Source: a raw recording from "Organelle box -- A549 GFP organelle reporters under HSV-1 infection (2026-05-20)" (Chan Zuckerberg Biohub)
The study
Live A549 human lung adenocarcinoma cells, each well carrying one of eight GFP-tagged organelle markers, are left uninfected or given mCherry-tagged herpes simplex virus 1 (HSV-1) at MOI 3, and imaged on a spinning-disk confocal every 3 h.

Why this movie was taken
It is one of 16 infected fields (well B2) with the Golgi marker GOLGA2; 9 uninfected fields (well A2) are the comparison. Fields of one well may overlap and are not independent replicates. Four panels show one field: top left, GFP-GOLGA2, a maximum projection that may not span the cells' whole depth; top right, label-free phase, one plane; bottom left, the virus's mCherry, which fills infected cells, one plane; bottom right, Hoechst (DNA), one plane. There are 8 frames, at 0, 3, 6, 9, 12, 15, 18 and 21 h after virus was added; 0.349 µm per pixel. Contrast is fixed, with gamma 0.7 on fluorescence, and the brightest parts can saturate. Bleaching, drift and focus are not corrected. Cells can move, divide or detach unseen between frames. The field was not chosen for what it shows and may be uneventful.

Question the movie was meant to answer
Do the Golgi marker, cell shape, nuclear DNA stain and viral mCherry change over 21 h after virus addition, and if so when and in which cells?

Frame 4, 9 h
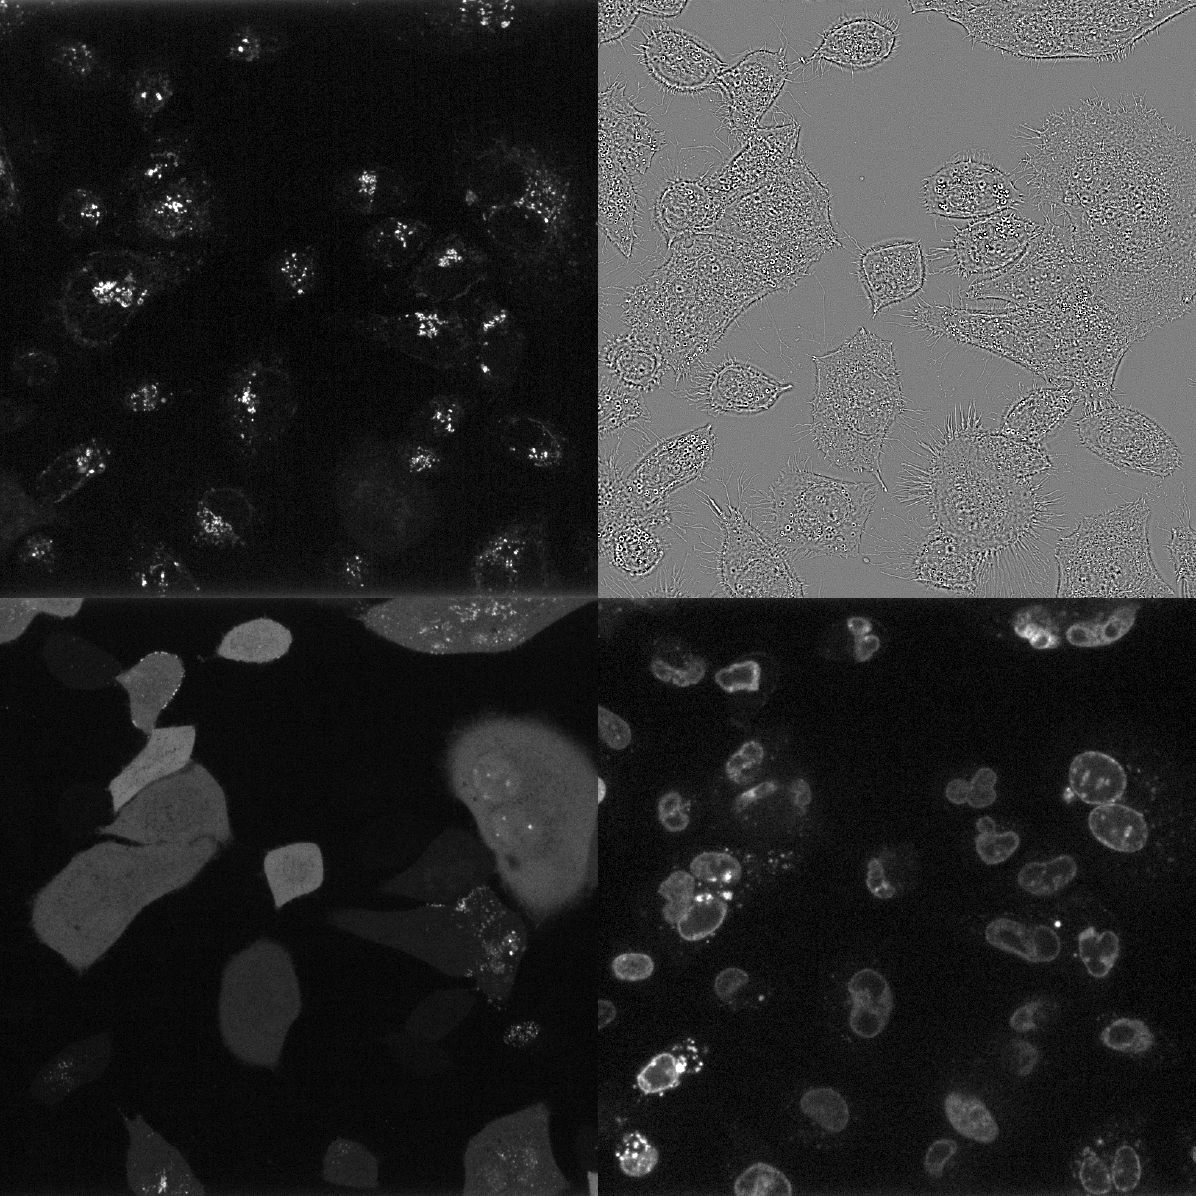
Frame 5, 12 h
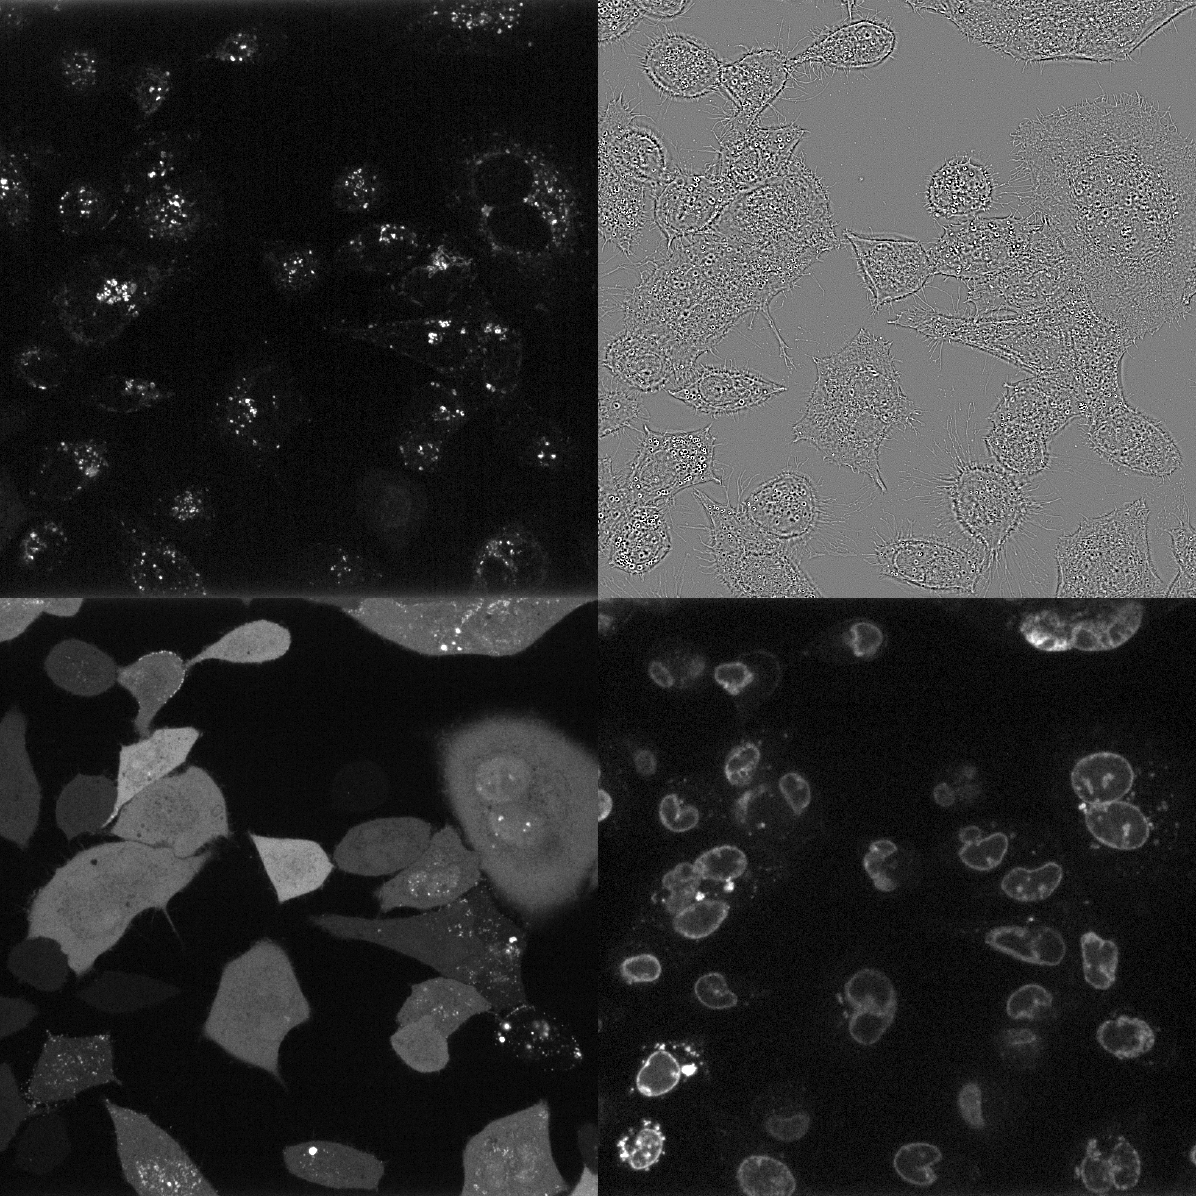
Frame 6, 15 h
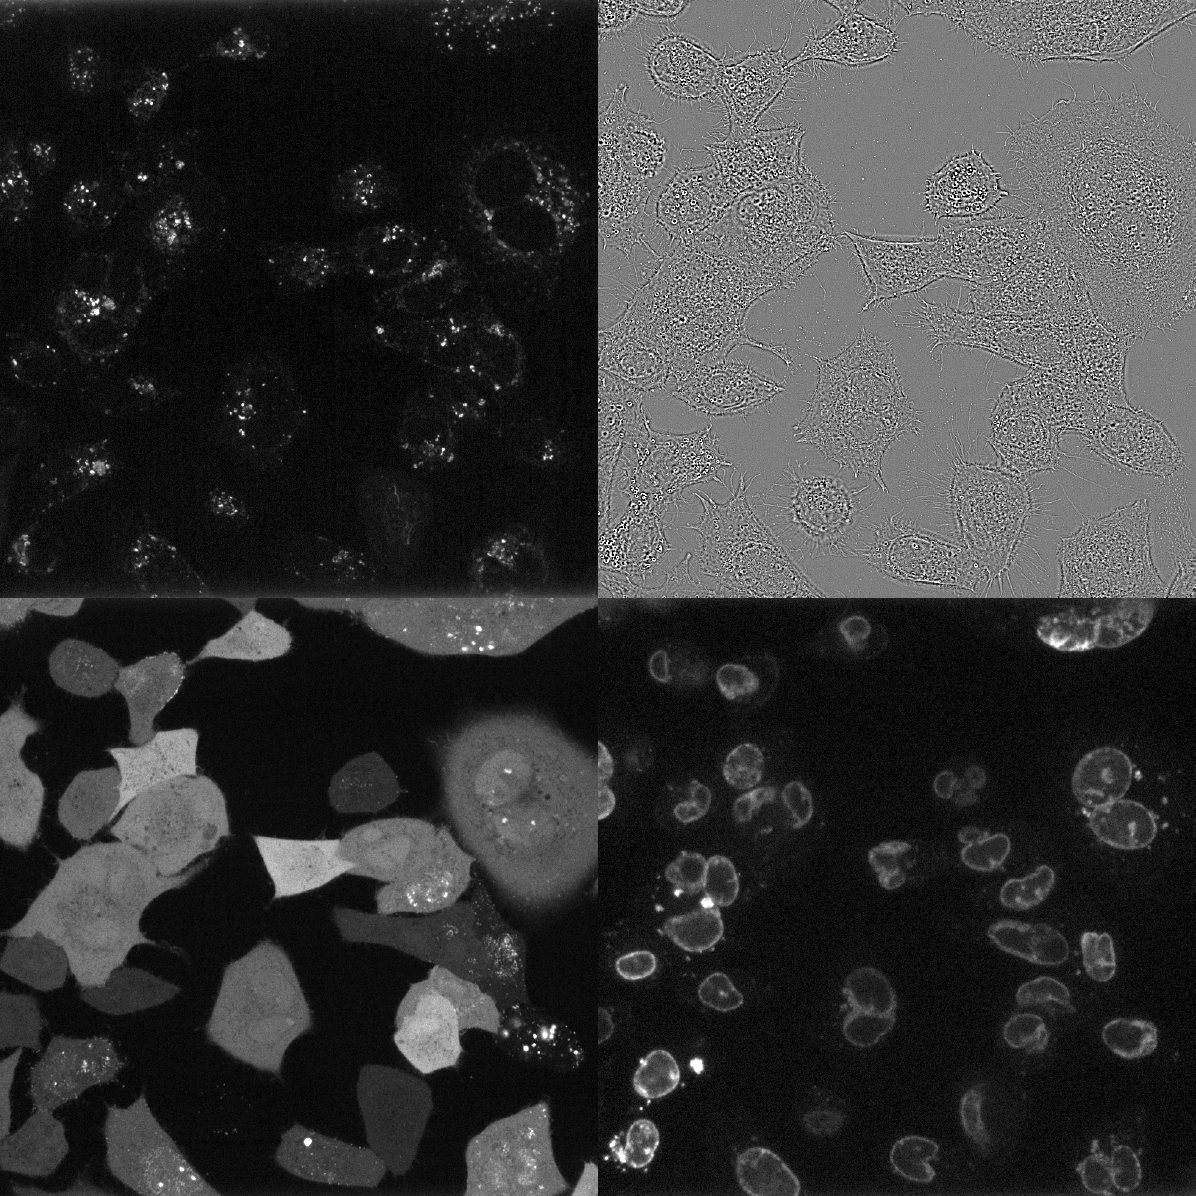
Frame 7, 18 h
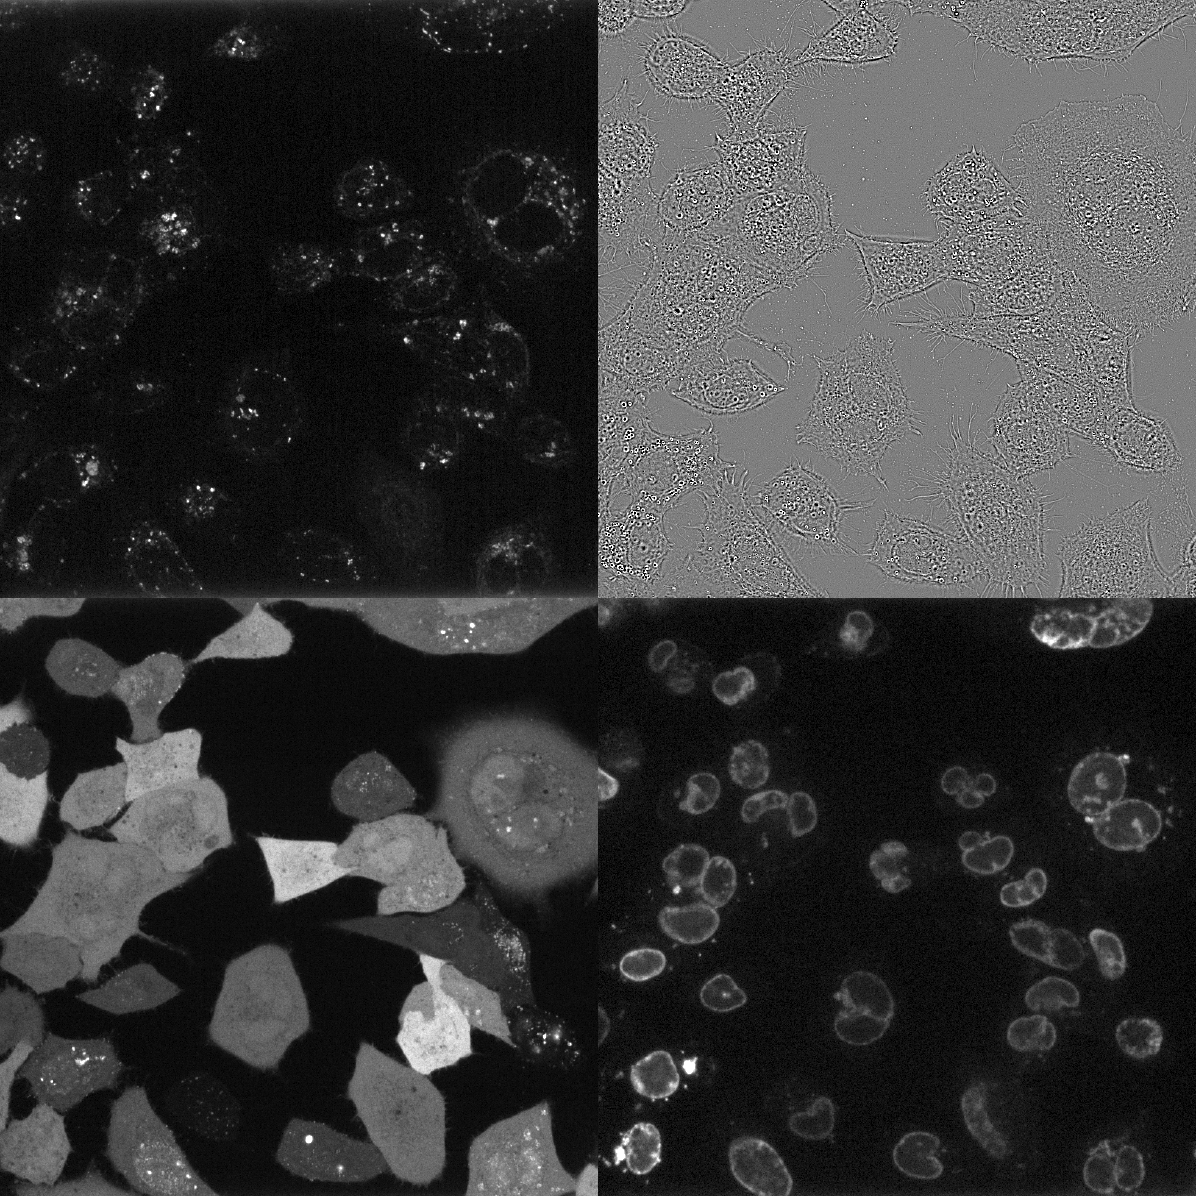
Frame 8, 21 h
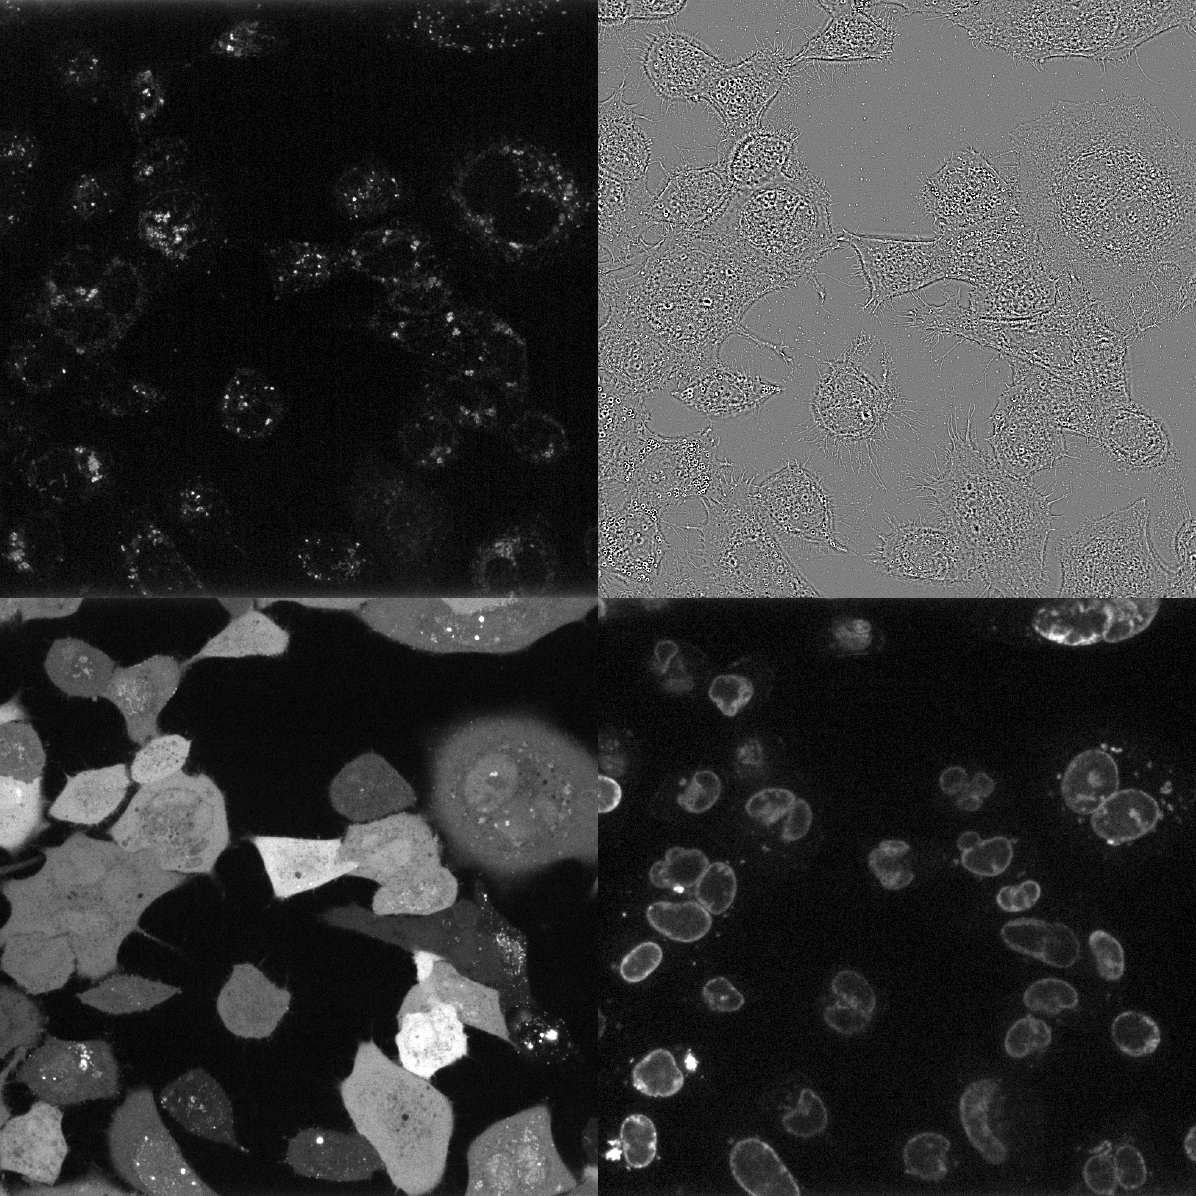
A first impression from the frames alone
Loss of a cell border with levelling of unequal mCherry, consistent with virus-driven fusion. Seen: at 12 h a sharp border separates a dimmer cell from a brighter, punctate one. At 15 h the border is gone and mCherry is level across both, and no border returns at 18 or 21 h. Known: soluble protein equilibrates quickly once cytoplasms join; wild-type HSV-1 rarely fuses cells, whereas syncytial variants do. Inference: these two cells fused between 12 and 15 h. Two cells reaching the same level by chance would not by itself remove the border.

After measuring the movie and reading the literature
Two infected cells appear to merge
Between 12 and 15 hours after herpes virus was added, one pair of touching infected lung-cancer cells lost its visible border and its red viral signal became level on both sides, most likely because the two cells fused, although the exchange of contents was not shown directly.

Untested first: no membrane label, no mCherry z-stack and no photobleaching exist here, so exchange of contents between the two cells was never observed. The closest available test, dilution of the brighter partner, was positive in 0 of 3 unequal pairs.

Herpes simplex virus carries its own membrane-fusion proteins, yet cell fusion is rare in HSV-1 infection (PMC5962101). The question is whether two touching infected cells here joined, or only came to look alike.

The observation stands for the one pair named. At 12 h a dark gap separates an upper cell (cytosol 30.9) from a punctate lower cell (37.3). At 15 h the gap is gone and the sides read 77.8 and 70.8; at 18 and 21 h they agree within 3%. The darkest path that could divide the bodies rises from 0.81 of local brightness at 12 h to 0.90-0.93, as in border-free cells, and intensity maps show cytosol continuous around two nuclei. About 9 other touching pairs in the field keep an interface (by eye).

Levelling is weak evidence. The starting difference was only about 1.2-fold, the dimmer cell was catching up, and the brighter cell rose instead of being diluted. The case therefore rests on border loss over three frames, and on the fact that pairs reaching equal brightness elsewhere still show a line. The path score is imperfect, since some true borders score 0.83-0.93.

In the same well, B_2_15 gives one further clear event: 24.1 against 7.4 with a sharp step at 15 h becomes 27.1 against 24.1 at 18 h and equal at 21 h. B_2_10 and B_2_3 give only candidates: one pair was already level at 12 h, the other still differed by 20% at 15 h. Fields share a well, so this is repetition, not replication, and uninfected wells have no cytosolic colour to test.

Fusion between 12 and 15 h is my best reading at about 0.75. Overlap outside the single mCherry plane, and catching up with a faint border, are the main rivals. The mCherry is one plane, not a projection, so a projection could not have made the loss, but a single plane and 3 h gaps could have hidden an interface. That the virus caused fusion is inferred.

No paper accompanies the data and the strain is unnamed. Fusion by syncytial strains, some isolates and Vero-passaged variants is known. What remains new is a live A549 example, and a caution that some cells measured singly after 12 h may be joined pairs.

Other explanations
1. Overlap: one cell over or under the other, with the interface out of the plane (about 0.12). For: overlap is common here. Against: the overlapping lower-right pair keeps a sharp step for 9 h, and both nuclei of the focal pair lie side by side in plane.
2. Independent expression catching up, with a border too faint to see (about 0.09). For: A lagged and was rising fast, both cells rose, no dilution of B was seen, and some real borders score as weakly as the focal pair. Against: levels stay within 3% at 18 and 21 h and a line remains visible in other level pairs.
3. Sister cells never fully separated (about 0.02). Against: unequal signal and a dark gap at 12 h.
4. Focus, drift, saturation or repeated frames (about 0.02). Against: neighbouring borders are sharp in the same frames and shapes change.
If fusion is real, a cause other than the virus is not excluded: multinucleate cells exist in an uninfected field.

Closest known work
Nearest opened: PMC5962101 (passages). It says cell fusion rarely occurs in HSV-1 infections, that mutations in four genes give syncytia, and that wild-type KOS or 17 forms syncytia in Vero cells with salubrinal (12-18 h). Same: fusion of infected cells at similar times. Differs: fixed ZO-1 staining, drug or mutant, not live A549. What is left as new: only a live example in A549.
PMC10675736 (opened): isolate HB94 strongly fuses cells, HN19 shows only a small portion of membrane fusion; syncytium assay in fixed Vero cells.
PMC10892784 (opened): syncytial strain ANG; its gB enhances cell-cell fusion in a reporter assay.
PMC12499918 (opened): syncytial variants arise on Vero passage, relevant to stock drift.
PMC13556964 (opened): review of syncytium-forming HSV-1.
PMC4431828 (abstract only): protein transfer from VZV-infected cells to axons; another virus.

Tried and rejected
Withdrawn: my first draft said the bright partner in B_2_15 fell from 46 to 28 and that in B_2_3 stalled at 105, as signs of mixing. The 46 was a spot over the nucleus and puncta. Area medians show no fall: B_2_15 bright 19.9, 24.1, 27.1, 33.3 at 12-21 h; B_2_3 bright 68.9, 103.2, 122.3, 142.4, 152.1 at 9-21 h. So the dilution test is positive in 0 of 3 unequal pairs.
B_2_3 reduced to a candidate: dim 32.5, 97.7, 146.6, 170.9 at 12-21 h; ratio 0.31, then 0.80, 1.03, 1.12. A 20% difference at 15 h is not what full mixing predicts.
B_2_10 reduced to a candidate: the two cells already read 18.7 and 19.4 at 12 h and touch by a narrow neck, so levelling was not seen, only two nuclei in one rounded body later.
Rejected: B_2_10 upper-right pair (line remains) and B_2_15 lower-left pair (border still visible at 21 h).
Failed measurements: a check returned nothing; the B_2_3 bright polygons in a check fell partly on background and were redone; two control spots in a check (B_2_10 second pair, 18 and 21 h) fell on background. The path score in B_2_15 stayed at 0.76-0.94 after the step vanished, partly because of puncta. All candidates were picked by eye.

